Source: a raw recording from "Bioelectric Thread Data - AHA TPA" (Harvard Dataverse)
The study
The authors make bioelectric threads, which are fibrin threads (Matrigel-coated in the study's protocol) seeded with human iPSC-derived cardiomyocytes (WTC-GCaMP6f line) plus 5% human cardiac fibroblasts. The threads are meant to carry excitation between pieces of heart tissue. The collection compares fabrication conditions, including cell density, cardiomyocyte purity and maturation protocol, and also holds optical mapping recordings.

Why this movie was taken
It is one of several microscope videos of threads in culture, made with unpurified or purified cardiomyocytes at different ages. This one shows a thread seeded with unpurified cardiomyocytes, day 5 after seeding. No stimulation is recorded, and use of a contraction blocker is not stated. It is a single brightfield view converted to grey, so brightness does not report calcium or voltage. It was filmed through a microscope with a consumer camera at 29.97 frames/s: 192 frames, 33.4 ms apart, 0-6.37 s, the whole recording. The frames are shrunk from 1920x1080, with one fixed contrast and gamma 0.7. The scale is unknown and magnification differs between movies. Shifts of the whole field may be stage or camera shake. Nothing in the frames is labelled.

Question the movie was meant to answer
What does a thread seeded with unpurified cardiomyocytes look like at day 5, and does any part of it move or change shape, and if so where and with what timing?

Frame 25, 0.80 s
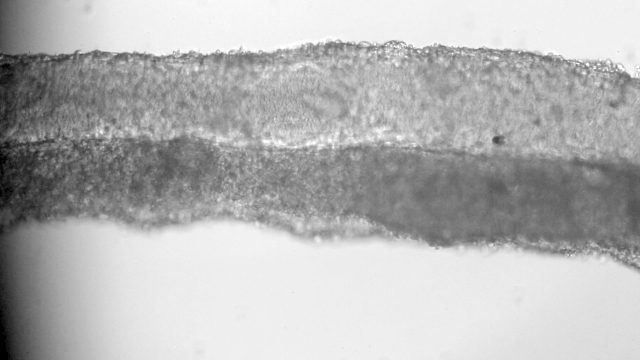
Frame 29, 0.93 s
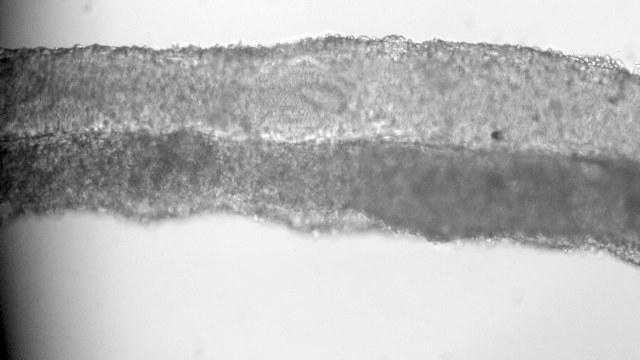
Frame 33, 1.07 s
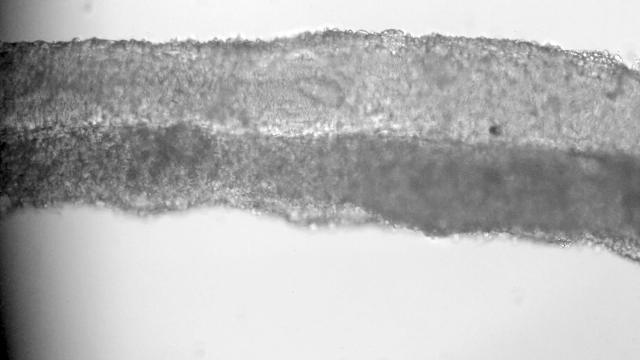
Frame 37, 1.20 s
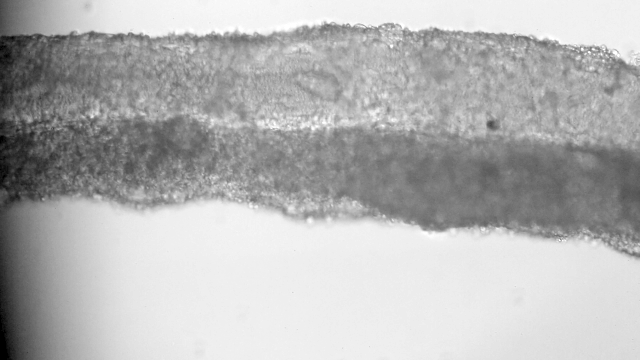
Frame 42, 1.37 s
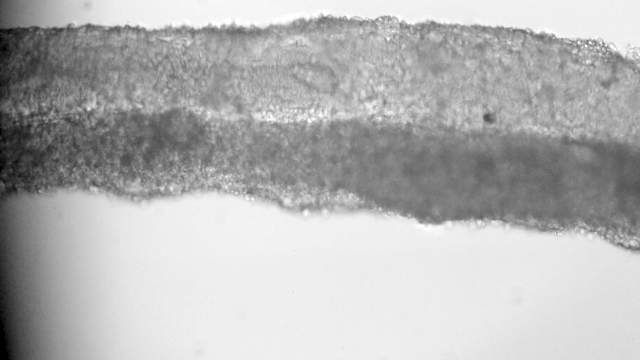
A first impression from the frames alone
Two nearly identical slow pulses, with a steady outward push of over 0.9 s and a decaying return, about 3.7 s apart. Seen: the thread leaves near-rest at about 0.65 s and 4.32 s, turns at about 1.60 s and 5.27 s, and follows the same path, gradient and shape change both times. Known: iPSC-cardiomyocyte twitches usually rise in a few tenths of a second and slow toward the peak. This push is slower and almost linear. Inference: it could be a prolonged contraction, a fused burst of excitations followed by a pause, fast twitches filtered by a slack thread, or periodic outside motion. A burst-pause pattern in an unpurified day 5 thread would be notable. Two cycles give only one interval, so rhythm is not established.

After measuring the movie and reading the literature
Heart thread's slow pulses: probably single long beats
In one lab-grown heart thread, both recorded swings, 3.67 seconds apart, look like single contractions lasting about a second in a floppy thread that then drifts back passively, but no calcium or drug test exists to prove the cause.

First, what cannot be tested: there is no blocker, calcium or voltage signal and no landmark fixed to the dish. The motion is measured; its cause is inferred.

In 2 of 2 recorded pulses, one thread leaves rest at about 0.62 and 4.29 s, moves at nearly constant speed and turns at about 1.6 and 5.3 s. Only the first return is complete; its late part is exponential. The pulses superpose at a lag of 3.67 s. The opening drift matches the slope one lag later, a hint of an earlier pulse, but one interval does not establish a rhythm.

Camera shift is excluded as far as the optics go: static marks move 0.2 px or less. The thread also shortens by 0.34-0.65%, narrows and rotates. Rest frames shifted rigidly and blurred give at most 0.045%. Tilt or rolling may add to the shortening, since focus changes and patch strains are mixed in sign.

Deformation leads position. At 2.3 s only 12-21% of the shortening remains, against 48-49% of the displacement. The late return therefore looks like passive recoil of a slack thread in liquid. An overdamped model gives a single drive block about 0.9 s wide, and that width holds for time constants from 0.3 to 1.5 s. Against a simple version, shortening itself rises slowly, lower-band shortening at first recovers hardly faster than position, and rotation keeps a tail to about 3.5 s. So drag explains the late return better than it explains the slow push; the contraction itself seems long. A brief 0.3 s twitch with the same drag would rise in 0.28 s, not the measured 0.70 s.

A fused burst is not supported, but only partly tested. Ripple on the ramp does not exceed rest noise, and planted bursts of brief or well-spaced twitches would show. Tightly fused or broad ones would not.

Slow pulses appear in 2 of 4 other movies, both of purified cells; the unpurified day 3 thread twitches briefly every 3 s, and the maturation thread is fast. The exact waveform is clear in none of them. One movie per condition, at differing magnification, allows no claim about purity or age.

The record reports no such kinetics and no source paper was found. The nearest paper opened, PMC6004416, describes fibrin microthreads contracting at 0.84 Hz on day 7; only this slower waveform is left as new. Cooling slows such cells (PMC10098744), but temperature here is unknown. I judge a prolonged spontaneous contraction with passive recoil about 65% likely: a slow case of a known kind.

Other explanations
1. Fused burst then pause (about 10%). Ramp residual, six-track mean, is 0.09-0.12 px, like rest (0.075-0.119). Planted bursts of 0.17 s twitches every 0.20-0.45 s leave 0.23-2.1 px, and 0.30 s twitches every 0.33 s or slower 0.27-0.8 px, so these are disfavoured. Bursts of 0.30 s twitches every 0.25 s or less, and 0.45 s twitches at all four spacings, leave 0.03-0.11 px and are invisible to this test; the smooth plateau control itself leaves 0.125 px.
2. One brief twitch slowed only by drag (about 4%). A 0.30 s drive with tau 0.8 s gives a 10-90% rise of 0.28 s; measured 0.70 s; a 0.9 s drive gives 0.75 s. Against it too: shortening itself lasts 0.7-1.1 s. Disfavoured within the linear model only.
3. Outside motion of dish or liquid (about 8%). Against: shortening far above the rigid-shift control. For: no landmark fixed to the dish was found, and liquid flow could bend a slack thread.
4. Contraction outside the view, with this part moved, tilted or rolled passively (about 13%). For: gradient toward the shaded edge, onset lag of about 35 ms to the right, focus change, mixed patch strains. Against: shortening in both bands. The lag is about one frame and cannot show conduction.

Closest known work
Nearest: PMC6004416 (opened, searched passages): pluripotent-stem-cell cardiomyocytes on fibrin microthreads contract within 7 days, at 0.84 Hz (day 7) to 1.03 Hz (day 21). Same: spontaneous contraction on a fibrin thread, strain by speckle tracking. Differs: about three times faster. Left as new: only the waveform in one thread, a roughly 1 s contraction with a slower whole-thread return; that is description, not a new mechanism.
PMC10528042 (opened, passages): fibrin fibres with iPSC cardiomyocytes beat in synchrony after day 2; no pulse shape in the passages read.
PMC11161509 (opened, passages): fibrin tubes beat at 65 per minute; faster, different geometry.
PMC10098744 (opened, passages): beating slows on cooling, 0.49 Hz at 24 C, stopping near 20 C. Slow beating is the same; it is a lead for the interval, not a test.
PMC7381987 (opened, passages): engineered tissue with 5% cardiac fibroblasts and measured relaxation kinetics; not free threads.
PMC7511828 (opened, passages): fast then slow relaxation motion in adherent sheets; not free threads.

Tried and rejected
Camera shift, repeated frames and illumination change as causes. Ripple or steps on the ramp: none above rest noise, with planted bursts as partial positive control. Trackers on faint marks above and below the thread lost lock and the lower-right tracker jumped; discarded, with background registration used instead. Patch-level strain not used because of focus change. Onset spread not read as conduction. My earlier reading that most of the rotation ends with the shortening was narrowed: 18-19% remains at 2.3 s. Projection and averaging: this is one transmitted view, so out-of-plane motion is projected into it; each patch averages many cells; 30 frames/s, shrinking and six-track averaging may hide fine ripple. None of these would create a 34-46 px excursion or its slow course, and frames are not averaged in time; tracker smoothing (7 frames) applies only to velocity. Searches without a match for this waveform: checks.

